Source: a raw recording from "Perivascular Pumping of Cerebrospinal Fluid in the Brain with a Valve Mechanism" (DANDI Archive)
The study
The authors image penetrating branches of the middle cerebral artery in living mice by two-photon microscopy, at two depths (0 and 100 µm), and puff air on the whiskers to study functional hyperemia, the blood-flow response to neural activity. They ask how arterial wall motion could move cerebrospinal fluid along the spaces around these vessels.

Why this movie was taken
It is one of many such recordings and was not chosen for what it shows, so it may be uneventful. Male C57BL/6JRj mouse, 104 days old; upper plane (0 µm), cerebral cortex. FITC dye in the blood makes vessel lumens bright, so their width reports vessel diameter; the vessel wall and the fluid around it are not labelled. One grayscale panel: the penetrating artery is the round profile near the centre, with other vessels around it. Baseline 0 to 30 s, air puffs 30 to 60 s (protocol timing), no stimulus 60 to 91 s. 180 frames; each averages 30 raw frames (0.5 s), so heartbeat pulsation is not resolved. Contrast is fixed, gamma 0.8, enlarged 3x; motion and bleaching are not corrected. Comb-like edges would be a scan artefact. Scale not recorded; the picture may be rotated or mirrored.

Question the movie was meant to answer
Does the width of the penetrating artery's lumen change around whisker stimulation, and if so when and how?

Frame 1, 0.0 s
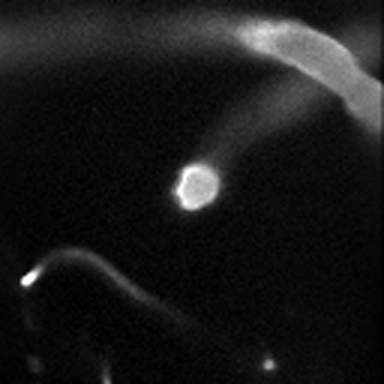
A penetrating arteriole is carrying blood from the brain surface down into the cortex, and at rest the smooth muscle wrapped around it holds it partly constricted. That tone sets how much blood reaches the capillaries below. From other work, whisker deflection activates neurons in the barrel cortex, and signals from neurons, astrocytes and endothelium then relax the muscle over about a second, widening the lumen. The wall would then push on the surrounding fluid-filled space, which is why the authors track its motion; neither wall nor fluid is labelled here, so only the lumen reports on them.

At the start of baseline the arteriole is open and perfused, cut nearly crosswise as a round profile. Its rim is brighter than its core, as expected if red cells, which exclude the FITC, travel centrally and leave a plasma-rich layer at the wall. A faint, out-of-focus limb runs from it toward the large surface vessel, probably its feeding pial segment, though a true junction is not resolved. Thin vessels nearby are probably capillaries or small venules. The lumen outline is slightly indented on one side, perhaps from uneven wall tone. One frame cannot tell whether the diameter is steady; the next 30 s will show its spontaneous variation.

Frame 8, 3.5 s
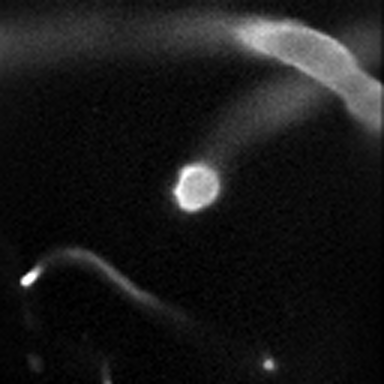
The arteriole's smooth muscle holds its tone for the first 2.5 to 3 s of baseline, and the lumen may then be starting to widen: at 3.5 s it is about 3% wider than over the first seconds, several times the frame-to-frame noise. No puff is due yet, so a real widening would be spontaneous, from a brief fall in muscle tone. The shallow indentation stays on the same side, so it belongs to the vessel's shape here rather than to a passing contraction.

The faint limb leading to the arteriole brightens by almost a tenth between about 2 and 3 s, without a measurable change in breadth. If this is the feeding pial segment, its muscle could be relaxing along with the arteriole's, as arterioles in other work do spontaneously over several seconds. However, a small axial shift of the brain would also brighten an out-of-focus vessel and might alter the apparent lumen. One slightly wider frame cannot separate these; a true relaxation should last for seconds and show in the sharply focused lumen.

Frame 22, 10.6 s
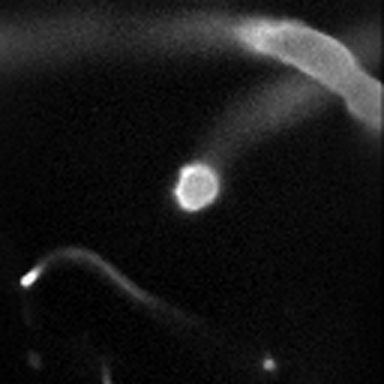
The arteriole makes a small spontaneous dilation during baseline, before any puff. From 3.5 s its lumen widens a little more, to about 4% above its width in the first seconds by 4 to 5 s, stays near that until about 8 s, and has lost roughly half of the gain by 10.6 s. The muscle has probably loosened slightly and is tightening again. In other work, arterioles fluctuate at around 0.1 Hz without stimulation (PMC8270975), and small movements or changes in arousal could also do this; nothing here records them. The outward movement is largest on the sides away from the presumed feeding limb, while the indentation and bright plasma rim persist.

The presumed feeding limb keeps the extra brightness it gained near 3 s while the arteriole narrows again. A shared focal shift should have moved both together, so this favours real wall motion in the arteriole, although the nearly simultaneous start leaves some doubt. The limb shows no measurable widening of its own.

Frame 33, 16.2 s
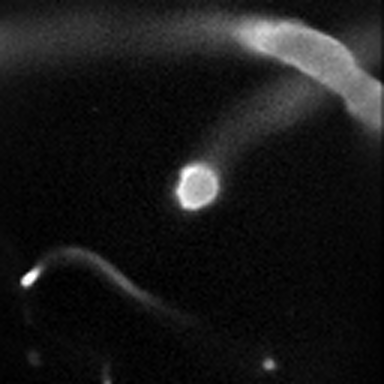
The arteriole completes its recovery from the small spontaneous dilation and is back at its starting tone. From 10.6 to 16.2 s its lumen narrows gradually by about 2%, ending at, or slightly below, its width in the first seconds. The side indentation and bright plasma rim persist. The whole event, from about 3 to 15 s, is as long as about one cycle of the slow vasomotion known from other work (near 0.1 Hz), but one event does not show a rhythm. The muscle is probably returning to its balance between calcium-driven contraction and blood pressure.

The presumed feeding limb dims near the end of this interval but shows no measurable change in breadth. A short vessel segment at the edge of the field brightens abruptly around 13 to 14 s and then fades, while the arteriole continues its smooth narrowing without a step. That fits slight focal movement in the segment and shows that such movement does not by itself change the arteriole's measured width much.

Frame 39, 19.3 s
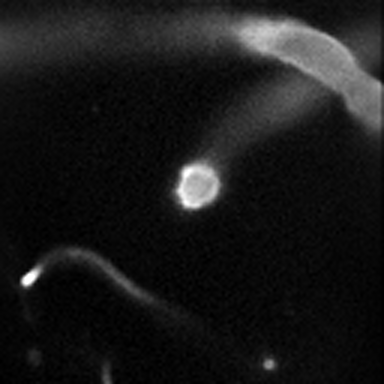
The arteriole keeps its resting tone, and two thirds of the way through baseline I see no new vasomotor event. From 16.2 to 19.3 s its lumen stays within about 1% of the same width, with the same side indentation, so the narrowing that ended near 16 s did not continue into constriction, nor has another spontaneous dilation begun.

The presumed feeding limb brightens abruptly just before 19.3 s, by several percent, without a clear change in breadth. Its muscle could be relaxing slightly, but the arteriole does not widen with it. A small focal shift is therefore the better explanation. The brightness contrast between the arteriole's plasma-rich rim and its core is unchanged, so there is no sign of a new distribution of red cells and plasma.

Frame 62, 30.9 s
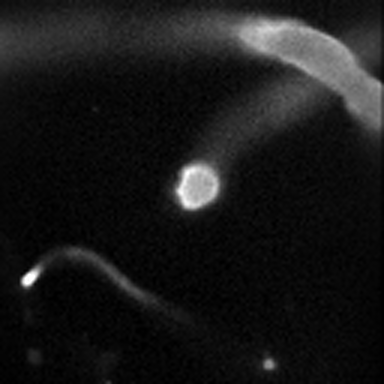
The arteriole reaches the start of the air-puff period with its resting tone little changed. From 19.3 s its lumen narrows by only about 1 to 2%, to its narrowest of baseline near 25 s, and at 30.9 s is about 1% narrower than at 19.3 s, with the same side indentation. No second spontaneous dilation has followed the small one near 3 to 15 s. By protocol timing the puffs have been on for only about 0.9 s. In other work, arterioles begin to widen roughly 0.5 to 1 s after whisker stimulation starts to activate neurons (PMC11369082), so the lack of widening here does not yet mean a missing response.

The presumed feeding limb brightens until about 22 s and fades again by about 27 s without a matching change in the arteriole, which points to focus. Between 28.9 and 30.9 s, the short vessel segment at the field edge nearly disappears. It probably left the focal plane, perhaps as the mouse moved slightly at puff onset; a local loss of plasma signal is less likely. Any response in the next seconds must therefore show in the sharply focused arteriole.

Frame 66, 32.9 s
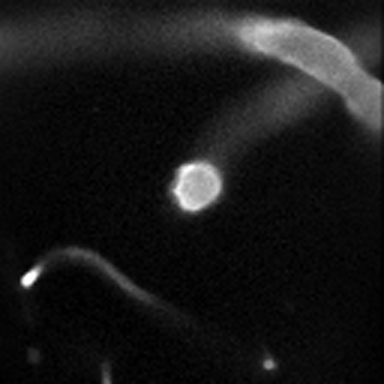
The arteriole is dilating quickly, far faster than in its small spontaneous dilation early in baseline. Its lumen is unchanged until about 31.5 s, begins to widen near 32 s, and by 32.9 s is about 10% wider than at 30.9 s; nearly all of this comes in the last second. Opposite edges move outward, so this is not sideways drift. The indented side persists as the profile grows.

The start, about 2 s after nominal puff onset, fits functional hyperemia: neural signals probably hyperpolarise the smooth muscle, calcium entry falls, and blood pressure pushes the slackening wall outward. It is somewhat later than the 0.5 to 1 s seen in other work, but the true puff time is not recorded here. Arousal or movement could also contribute. The large surface vessel keeps its width within the noise, so the widening is not field-wide, and the presumed feeding limb shows no convincing widening.

The short edge segment reappears at 32.4 s, so focus did shift, but similar changes during baseline left the arteriole's width unchanged. Whether the widening lasts will test this reading. The outward wall motion would squeeze the surrounding fluid, which is not visible here.

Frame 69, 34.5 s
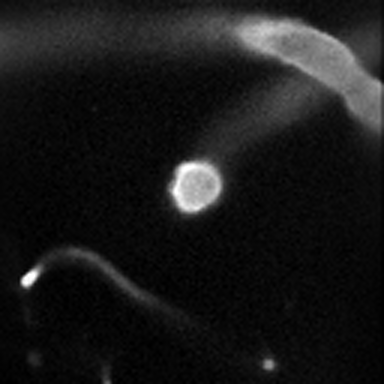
The arteriole keeps dilating, but more slowly, and its widening has nearly stopped by 34.5 s. From 32.9 s its lumen widens by another 4 to 5%, most of it in the first half second, to about 15% above its width at 30.9 s. It does not fall back, so the rapid widening near 32.5 s was no flicker. The smooth muscle is probably still relaxing under neurovascular signals while the puffs continue, and the slowing suggests that the wall is nearing a new balance between blood pressure, residual tone and elastic stretch.

The extra width appears mainly on the indented side and the side adjoining it, while the opposite edge barely moves. The wall may yield unevenly around its circumference, though a change this small could also include slight drift.

The short edge segment dims and returns from frame to frame while the arteriole stays wide, which weakens focal shift as the cause of the dilation. The large surface vessel is wider by 1 to 2% at most, and the presumed feeding limb shows no measurable widening, although its blur could hide a small one.

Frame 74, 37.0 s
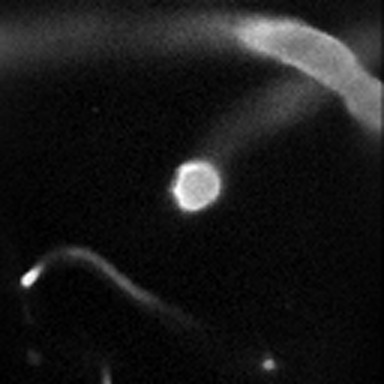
The arteriole begins to regain tone directly after its peak, although by protocol timing the puffs continue. Its lumen starts to narrow right after 34.5 s, without a lasting plateau at full width, and by 37.0 s it has lost about 4%, a little over a quarter of the gain since 30.9 s. It remains about a tenth wider than before the dilation. The retreat is strongest on the indented side and the side next to it, where the widening was also strongest, with smaller inward movement elsewhere.

Neurons may be adapting to repeated puffs, a brief arousal at puff onset may be passing, or the stretched smooth muscle may be contracting again; the lumen alone cannot separate these. In awake mice in other work, arterioles reached an early peak within 5 s and then widened further while 30 s of puffs went on (PMC9780254), so an early decline is not the only possible course. An inward-moving wall would make room for surrounding fluid to return.

The presumed feeding limb dims slightly, probably from focus. The large surface vessel changes too little to share the arteriole's retreat.

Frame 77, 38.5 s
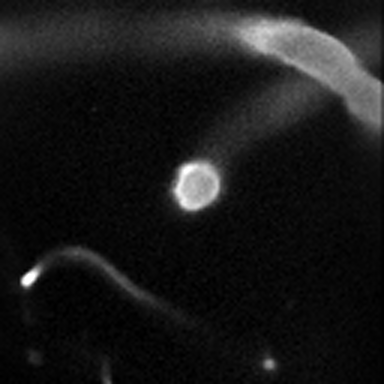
The arteriole keeps narrowing at about the same pace while, by protocol timing, the puffs continue. From 37.0 to 38.5 s its lumen loses another 2 to 2.5%, so a little over half of the dilation remains. The indented side looks slightly more notched, the same place where the wall yielded most during dilation, so muscle there is probably regaining tone.

The steady pace suggests that dilator signals are fading, or that contraction is returning, as one continuous process rather than settling at a new balance. The wall is moving inward several times more slowly than it moved outward, so any return of surrounding fluid should be gentler than its displacement was.

The presumed feeding limb becomes fainter without a clear change in breadth, which fits a slight focal shift rather than dilation. The large surface vessel keeps its width over this interval.

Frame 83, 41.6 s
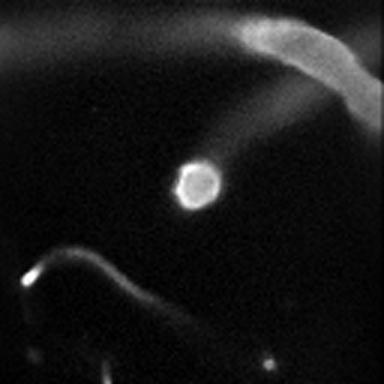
The arteriole narrows a little further and then nearly pauses while, by protocol timing, the puffs continue. From 38.5 to 40.0 s its lumen loses about another 2%, and from 40.0 to 41.6 s it holds within about 1%. Roughly 40% of the early dilation remains, so the lumen is still some 6% wider than at 30.9 s. The whole profile also drifts slightly, with opposite edges going the same way, which is not wall motion.

The smooth muscle may be approaching a balance between remaining dilator signals and its returned tone, but 1.5 s of near-steady width is too short to call a plateau. With the wall nearly still on this timescale, it should drive little slow displacement of the surrounding fluid; heartbeat motion is averaged out.

The presumed feeding limb regains some brightness and the short edge segment wavers without a matching widening of the arteriole. The large surface vessel shows no lasting change in width.

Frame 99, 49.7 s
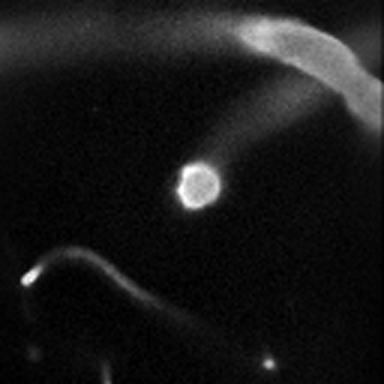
The arteriole is still regaining tone while, by protocol timing, the puffs continue. From 41.6 to 49.7 s its lumen narrows smoothly by 3 to 4%, so only about one sixth of the early dilation remains. The inward shift is clearest on the indented side, where the notch is now sharper, while the opposite edge hardly moves. The near-steady width around 40 to 41.6 s was therefore a pause in a slow decline.

The recovery is slowing, roughly as expected if the dilator drive fades gradually or the smooth muscle contracts against it. Neuronal adaptation to repeated puffs could do the first, but neither is recorded here. The lumen is again within the range of its own spontaneous fluctuation during baseline, so what remains need not be a response to the puffs. Inward wall motion this slow would let surrounding fluid return only gradually.

The presumed feeding limb wavers without a steady trend in breadth, so it does not show a separate dilation. The large surface vessel keeps its width over this interval.

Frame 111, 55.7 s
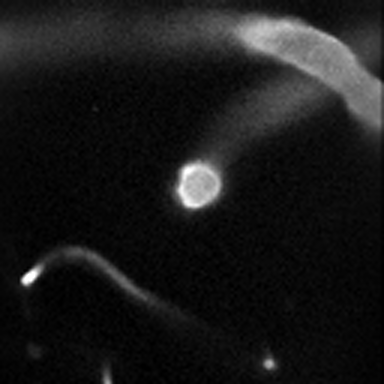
The arteriole has nearly stopped regaining tone and holds an almost steady width while, by protocol timing, the puffs continue. From 49.7 s its lumen narrows very slightly until about 52 s, then widens by 1 to 2% to about 54 s and keeps most of this. At 55.7 s the notch looks slightly softer. So the slow decline after the peak has ended. The smooth muscle is probably balancing whatever dilator signal remains against blood pressure and its returned tone. The lumen is 3 to 4% wider than just before the dilation, but its baseline fluctuation was as large, so the width alone cannot tell a small sustained dilation from spontaneous variation; a narrowing after the puffs end would favour the former.

The presumed feeding limb brightens from about 55 s, by several percent. Its muscle could be relaxing slightly, but the arteriole's small widening came earlier and does not follow it, so a focal shift is at least as likely. The large surface vessel keeps its width.

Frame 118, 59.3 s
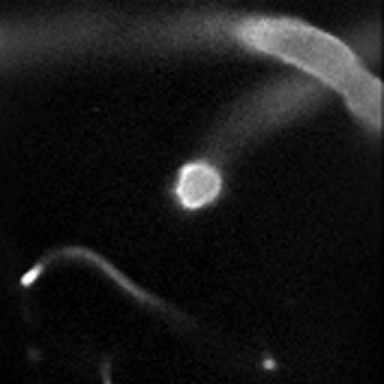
The arteriole may be relaxing slightly again in the last seconds of the nominal puff period. From 55.7 to 59.3 s its lumen widens by only 1 to 2%, all of it from about 57.8 s. The outward shift is mainly on the side facing away from the presumed feeding limb. It is far smaller and slower than the response near 32.5 s, and no larger than the spontaneous dilation early in baseline.

A small fall in muscle tone could do this, either from continuing dilator signals or from spontaneous vasomotion, which would not need the puffs. Movement of the brain is a serious alternative: between about 58 and 59.3 s the surface vessel shifts sideways abruptly and looks about 2% wider, and the presumed feeding limb and the short edge segment dim. The arteriole had begun to widen before most of this, so movement may not explain all of it.

By protocol timing the puffs are about to end, so any narrowing that follows should be judged against this slightly wider lumen.

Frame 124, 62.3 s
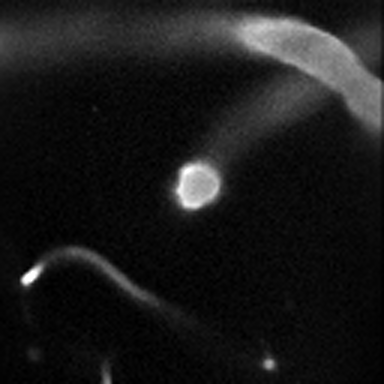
The arteriole's slight late widening ends as the puffs nominally stop, and it begins to regain tone. Its lumen is widest around 60 s, only a little wider than at 59.3 s, and by 62.3 s is about 1.5% narrower than this small peak. The indented side keeps its notch.

Fading neural drive would let calcium entry and contraction rise again, and the timing fits. But a narrowing this small could equally end a spontaneous fluctuation, because the arteriole made one of the same size before any puff. By protocol timing only about 2.3 s have passed since the puffs stopped, so most of any recovery should still be to come.

The large surface vessel looks about 3% wider than at 55.7 s and stays so, while the presumed feeding limb remains dimmer than it was before 59 s. The abrupt brain movement near 59 s probably left the tissue at a slightly different focal level; widening of the surface vessel itself cannot be excluded.

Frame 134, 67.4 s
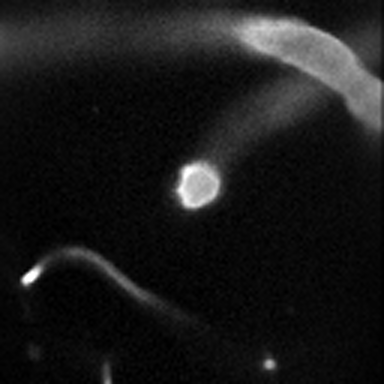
The arteriole regains a little more tone in the first seconds after the puffs. From 62.3 to 67.4 s its lumen narrows by 2 to 3%, slowly until about 65.5 s and then faster, so that it is now about 4% narrower than at its small peak near 60 s. It is then only about 1% wider than just before the early dilation, so the muscle is close to its resting balance and does not overshoot into constriction.

A narrowing that follows the nominal end of the puffs is what a small sustained dilation would produce as its drive fades. It supports that reading weakly, because the arteriole rose and fell by as much, over a similar time, during baseline without any stimulus. Most of the early dilation had faded during the puffs in either case.

The notch looks slightly sharper at 67.4 s, as inward movement would make it. The presumed feeding limb brightens slightly while the arteriole narrows, which again separates its changes from the arteriole's tone and fits a small focal shift. The large surface vessel does not narrow to match.

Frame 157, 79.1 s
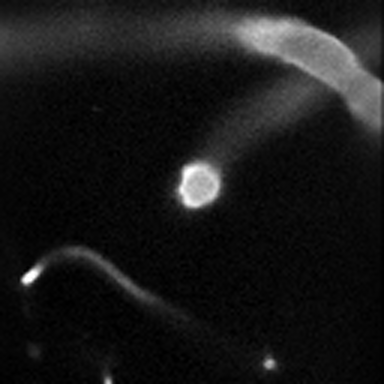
The arteriole settles back to its late-baseline tone during recovery. From 67.4 s its lumen first widens by about 1%, to near 70 s, then narrows slowly by 2 to 3% until about 77 s, and at 79.1 s it is at the width it had just before the early dilation. By protocol timing the puffs ended about 19 s ago, so no measurable dilation is left, and there is no constriction below the narrowest width of baseline. The muscle is probably back at its resting balance between contraction and blood pressure. The slow rise and fall is of the size of its spontaneous fluctuation.

The short edge segment fades to a blur from about 69 s and returns by 79.1 s, so focus shifted for about 10 s. The slight widening near 70 s coincides with the start of this and may not be wall motion, but the slow narrowing goes on while the segment stays blurred and so is more likely real. The presumed feeding limb shows no change in breadth that follows the arteriole.

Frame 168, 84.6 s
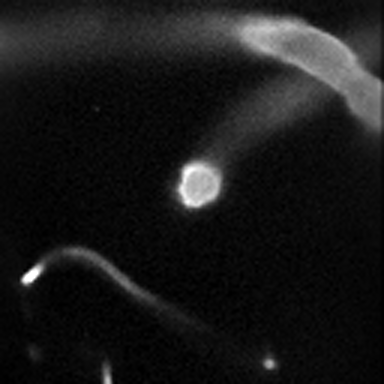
The arteriole stays close to its resting tone late in recovery. From 79.1 to 84.6 s its lumen widens by only 1 to 1.5%, gradually from about 81 s, which is within the range of its spontaneous fluctuation during baseline. By protocol timing the puffs ended almost 25 s ago, and the muscle shows neither a delayed constriction nor a dilation that could be tied to them. Contraction and blood pressure are probably close to balance, so the wall should be driving little slow movement of the surrounding fluid.

The presumed feeding limb brightens abruptly in the last second, and the short edge segment can be followed further into the field by 84.6 s. The arteriole takes no matching step, so these changes in separate vessels fit a slight focal shift better than a shared vascular response.

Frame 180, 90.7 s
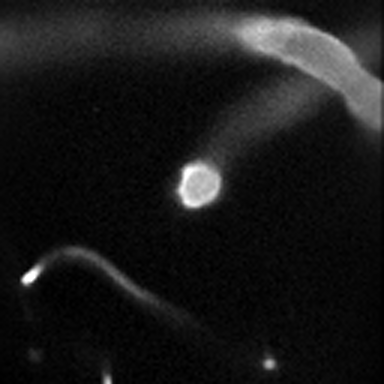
The arteriole ends the recording at its resting tone. From 84.6 to 90.7 s its lumen narrows by about 1%, with the same notch, to the width it had just before the early dilation, so the muscle shows no delayed constriction about 31 s after the nominal end of the puffs. The presumed feeding limb stays bright and the short edge segment wavers as focus shifts.

Over the whole movie, the arteriole made one large response: it began to widen about 2 s after nominal puff onset, peaked about 15% wider at 34.5 s, and had lost half of that by about 39.5 s and most of it by 50 s, while the puffs continued. Two small dilations of a few percent, one in early baseline before any puff and one near 60 s, show how much its width varies without a clear cause. The large response fits functional hyperemia with an early peak, probably as dilator signals faded or muscle tone returned. A single trial cannot exclude arousal or movement as the trigger. Any slow push on the surrounding fluid would have been strongest during the rapid widening near 32.5 s, but the fluid itself is unlabelled.

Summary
A penetrating arteriole carries blood from the brain surface into the cortex, and tone in its smooth muscle sets how much reaches the capillaries. In other work, neurons activated by whisker touch release signals, partly through astrocytes and endothelium, that relax this muscle. Blood pressure then widens the lumen, and the moving wall pushes on the surrounding fluid. Only the FITC-filled lumen is visible here.

Before any puff the arteriole made one small spontaneous dilation, about 4% at 4 to 5 s, which faded by about 15 s; it then stayed within about 2% until 31.5 s. Near 32 s, about 2 s after nominal puff onset, it began to widen quickly, by about 10% at 32.9 s and 15% at its peak at 34.5 s. It narrowed at once afterwards: half of the gain was lost by about 39.5 s and most of it by 50 s, while the puffs nominally continued. A second small dilation, of 1 to 2%, peaked near 60 s and was gone by about 67 s. The lumen then stayed within about 2% of its late-baseline width to 90.7 s, with no constriction below the baseline range. The large surface vessel changed by no more than about 3 to 5%, and did not follow the arteriole's rise and fall.

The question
Yes. The arteriole dilates by about 15% between 31.5 and 34.5 s, more than three times its spontaneous fluctuation, and mostly recovers during the puffs. The frames at 30.9, 34.5, 39.5 and 90.7 s show it best. The onset, peak and early decline are clear. The late course is not: between about 50 and 60 s the lumen is 2 to 5% wider than just before the dilation and narrows after the puffs end, as a small sustained dilation would, but a change as large occurred in baseline. The timing fits functional hyperemia, but one trial without a movement record cannot exclude arousal or locomotion.

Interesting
The dilation faded during the nominal stimulus. In awake mice in another study, arterioles reached an early peak and then widened further during 30 s of puffs, and this late part was reduced when astrocyte calcium was restrained (PMC9780254). This trial lacks such a clear late rise. Neurons may have adapted, muscle tone may have returned, or a brief startle may have caused the peak. I am confident of the decline, but not of its cause. In another recording of the same mouse at 100 µm, the arteriole widened by about 17% near 35 s, more strongly near 53 s, and again near 87 s, after the puffs. Its late course therefore varies, and it can dilate without a puff. Neuronal and muscle calcium imaging with running and pupil records would separate these.

The wall yielded unevenly: every side moved outward, but the indented side and the side next to it moved most, and later retreated most. Muscle tone or outside support may differ around the circumference, which would make fluid displacement uneven too. I am moderately unsure, since drift adds to edge motion. Motion-corrected radial tracking over many trials, with wall and fluid labels, would test it.

The large surface vessel widened slightly, by 2 to 3% after about 33 s and again near 59 s, but the second step came with an abrupt brain movement, so focus may explain both. It may be a vein, or an artery whose response was small; the faint limb near it is not proof of a junction. I am unsure. A depth stack, flow direction and an arterial wall dye would settle its identity.

